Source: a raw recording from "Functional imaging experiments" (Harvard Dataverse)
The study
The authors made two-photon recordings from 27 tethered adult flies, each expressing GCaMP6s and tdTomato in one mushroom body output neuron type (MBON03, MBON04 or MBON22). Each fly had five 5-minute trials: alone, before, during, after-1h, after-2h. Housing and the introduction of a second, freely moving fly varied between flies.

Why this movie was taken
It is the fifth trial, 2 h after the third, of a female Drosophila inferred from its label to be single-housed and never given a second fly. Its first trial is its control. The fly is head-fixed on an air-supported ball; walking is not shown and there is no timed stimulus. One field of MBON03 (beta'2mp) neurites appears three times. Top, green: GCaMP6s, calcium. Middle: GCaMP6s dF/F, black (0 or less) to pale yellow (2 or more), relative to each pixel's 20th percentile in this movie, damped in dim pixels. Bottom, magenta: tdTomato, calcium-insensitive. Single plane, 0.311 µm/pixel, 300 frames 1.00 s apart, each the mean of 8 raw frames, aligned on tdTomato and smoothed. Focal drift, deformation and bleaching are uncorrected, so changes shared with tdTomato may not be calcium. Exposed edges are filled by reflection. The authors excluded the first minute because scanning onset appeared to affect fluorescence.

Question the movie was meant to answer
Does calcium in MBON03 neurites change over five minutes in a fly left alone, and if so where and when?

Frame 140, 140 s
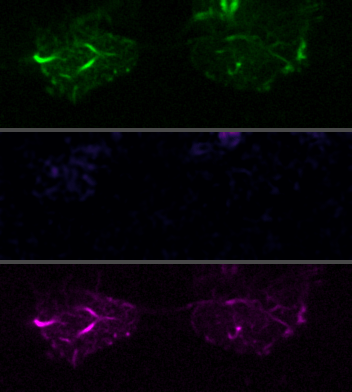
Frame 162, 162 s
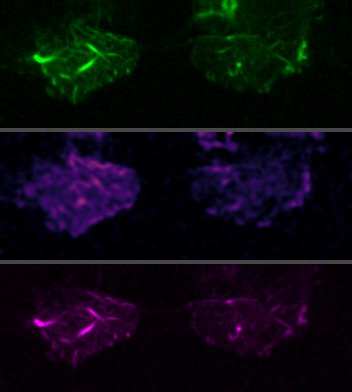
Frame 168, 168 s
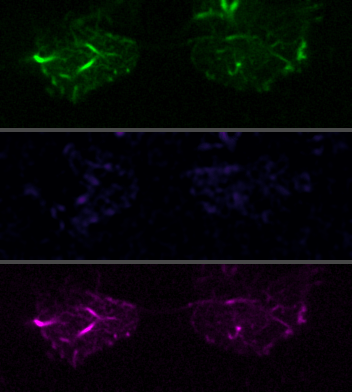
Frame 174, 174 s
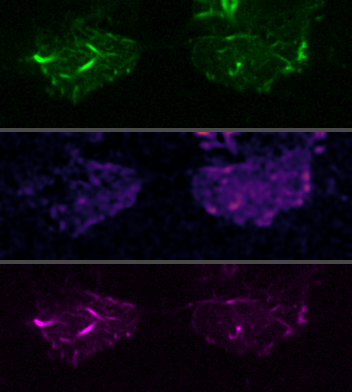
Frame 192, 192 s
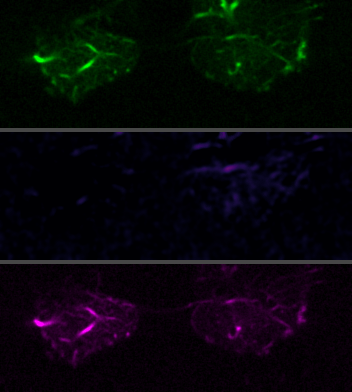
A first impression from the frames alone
Lateral swellings of the arch-side arbor follow the far arbor while their own mesh is weak. At 137, 197, 206, 216, 226, 240 and 274 s the far arbor is raised, the arch-side mesh is weak or dark, and the strip of swellings at the arch-side lateral edge is selectively raised. The notes treat these swellings as part of the weak partner. They could instead be boutons of the other cell, a minor bilateral output of the far arbor's cell, so calcium there would report the opposite neuron. Alternatives are that boutons of the arch-side cell respond at lower drive than its mesh, or receive local presynaptic input, or that these bright structures show small displacements most readily. The strip is also raised in arch-side bursts (174, 188, 295 s), so it may mix both cells.

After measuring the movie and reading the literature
Bright edge swellings mostly follow their own arbor
In one fly, a bright strip beside one nerve-cell arbor seemed to light up with the opposite arbor, but it mostly follows its own arbor in all five recordings, and it stood out because the display dims faint areas.

Which cell owns the swellings cannot be tested here: that needs one labelled MBON03 or a z-stack. What can be tested is timing and display, in one fly.

MBON03 is one cell per side, with a main axon to one hemisphere and a minor one to the other. Swellings beside one dendritic arbor that followed the opposite arbor would be an attractive sign of that minor axon. The first reader saw this at seven moments: far arbor lit, near mesh dark, swellings lit.

The picture is in the panel, but processing largely made it. Measured against their own baselines, swellings and mesh differ by 0.06 or less in 6 of the 7 frames. The panel draws the strip about twice as bright or more because its divisor carries an added offset, best fitted at 0.07, and the mesh is over six times dimmer than the strip. Without it, frame 216 reads 0.49 against 0.45. Over the movie, 38 of 240 frames are drawn with the strip more than twice its mesh; only 5, or 2 with a later baseline, have a true excess above 0.10. Frame 206 is a real exception.

The strip follows its own mesh more than the far mesh in 5 of 5 trials (0.87-0.94 against 0.71-0.87). In strong own-arbor bursts the mesh goes higher.

Against this reading, a small far-arbor term remains after own mesh, tdTomato and motion are removed, at p<0.05 in 3 of 5 trials, and in one it survives full haze subtraction. It is not clipping, nonlinearity or lag in the main movie. The strip also has a lower slope on its mesh than other bright neurites, unexplained, and in one trial its tdTomato shows a far-arbor term too, which points to motion or focus.

The far term is larger in the dim haze around the swellings, in 5 of 5 trials, and subtracting haze lowers the strip's term in all five. The opposite arbor's lateral edge shows none in five, but two other patches show similar terms in single trials. An added 0.2 of far signal is detected by the same regression. The haze may hold a thin process of the far cell, as anatomy allows, or out-of-focus or unevenly driven near neurites. Smoothing and a single plane could mix either.

The authors' paper was not found; the record does not mention this.

Verdict: the appearance is real, the selectivity is mostly a display effect, the other-cell reading is not supported, and a weak residual has no settled source.

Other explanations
1. The swellings are mainly boutons of the far arbor's cell: about 3%. Against: own-mesh correlation higher in 5 of 5 trials; strip rises in own-dominant frames while far mesh is low (main, 8 frames: strip 0.118, own 0.223, far -0.131). For: frame 206 and the far-term in 3 of 5 trials.
2. A minor process of the far cell in or near the strip adds a small signal: about 25-30%, compatible with the best explanation. For: haze far-term in 5 of 5; described anatomy. Against: 0 of 5 at the mirror edge; single plane, one fly; isolated far-terms elsewhere (medial edge in main, p<0.005; upper-lateral in after-1h, p<0.005).
3. Out-of-focus light or uneven drive within the arbor gives the residual: about 45%. For: near mesh lowers it in 5 of 5; tile range covers the main movie's value. Against: haze term survives near mesh in 5 of 5.
4. Motion or focus as source of the residual: about 15%. For: strip green and red correlate at 0.56-0.83; strip red itself has a far-term of 0.35 in after-1h. Against: red terms change sign between trials.
5. Lower-drive or saturating response of the near cell's boutons: about 10% for the residual. For: low slope. Against: square and cube terms do not remove it.

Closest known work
Nearest: PMC4273437 (Aso 2014; opened, passages). MBON-beta'2mp has dendrites in the contralateral beta'2mp, a main axon to CRE and SMP on the same side and a minor axon to the ipsilateral side (Figure 14 caption; figures not viewed). Same: anatomy that could put both cells' axons on one side. Differs: no calcium. What is left as new: only a possible weak mixed signal in the haze beside the strip, in one fly and untested for source.
PMC4416108 (Owald 2015; opened, passages): M4/6 boutons are large, spherical, outside the lobes in SMP and crepine. Differs: no bilateral spontaneous activity in the passages read.
PMC7909955 (Li 2020; opened, passages): MBON03 connectome contacts; does not settle whose processes lie here.
PMC10168698 (Aimon 2023; opened, passages): left and right components in turning. Differs: not MBON03.

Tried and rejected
Clipping: 0% of strip pixels in main, up to 3% elsewhere. Nonlinear own-mesh response: square and cube terms leave the main movie's residual. One-frame lags: residual remains in main. Motion: shifts, squared shifts and local red as covariates. Mirror test at the left lateral edge: no positive term in 5 of 5. Far-dominant frame averages: 2-6 frames per trial, too few to decide. Simple maximum-type floor: fits the panel worse (RMSE 0.077) than an added offset (0.040).

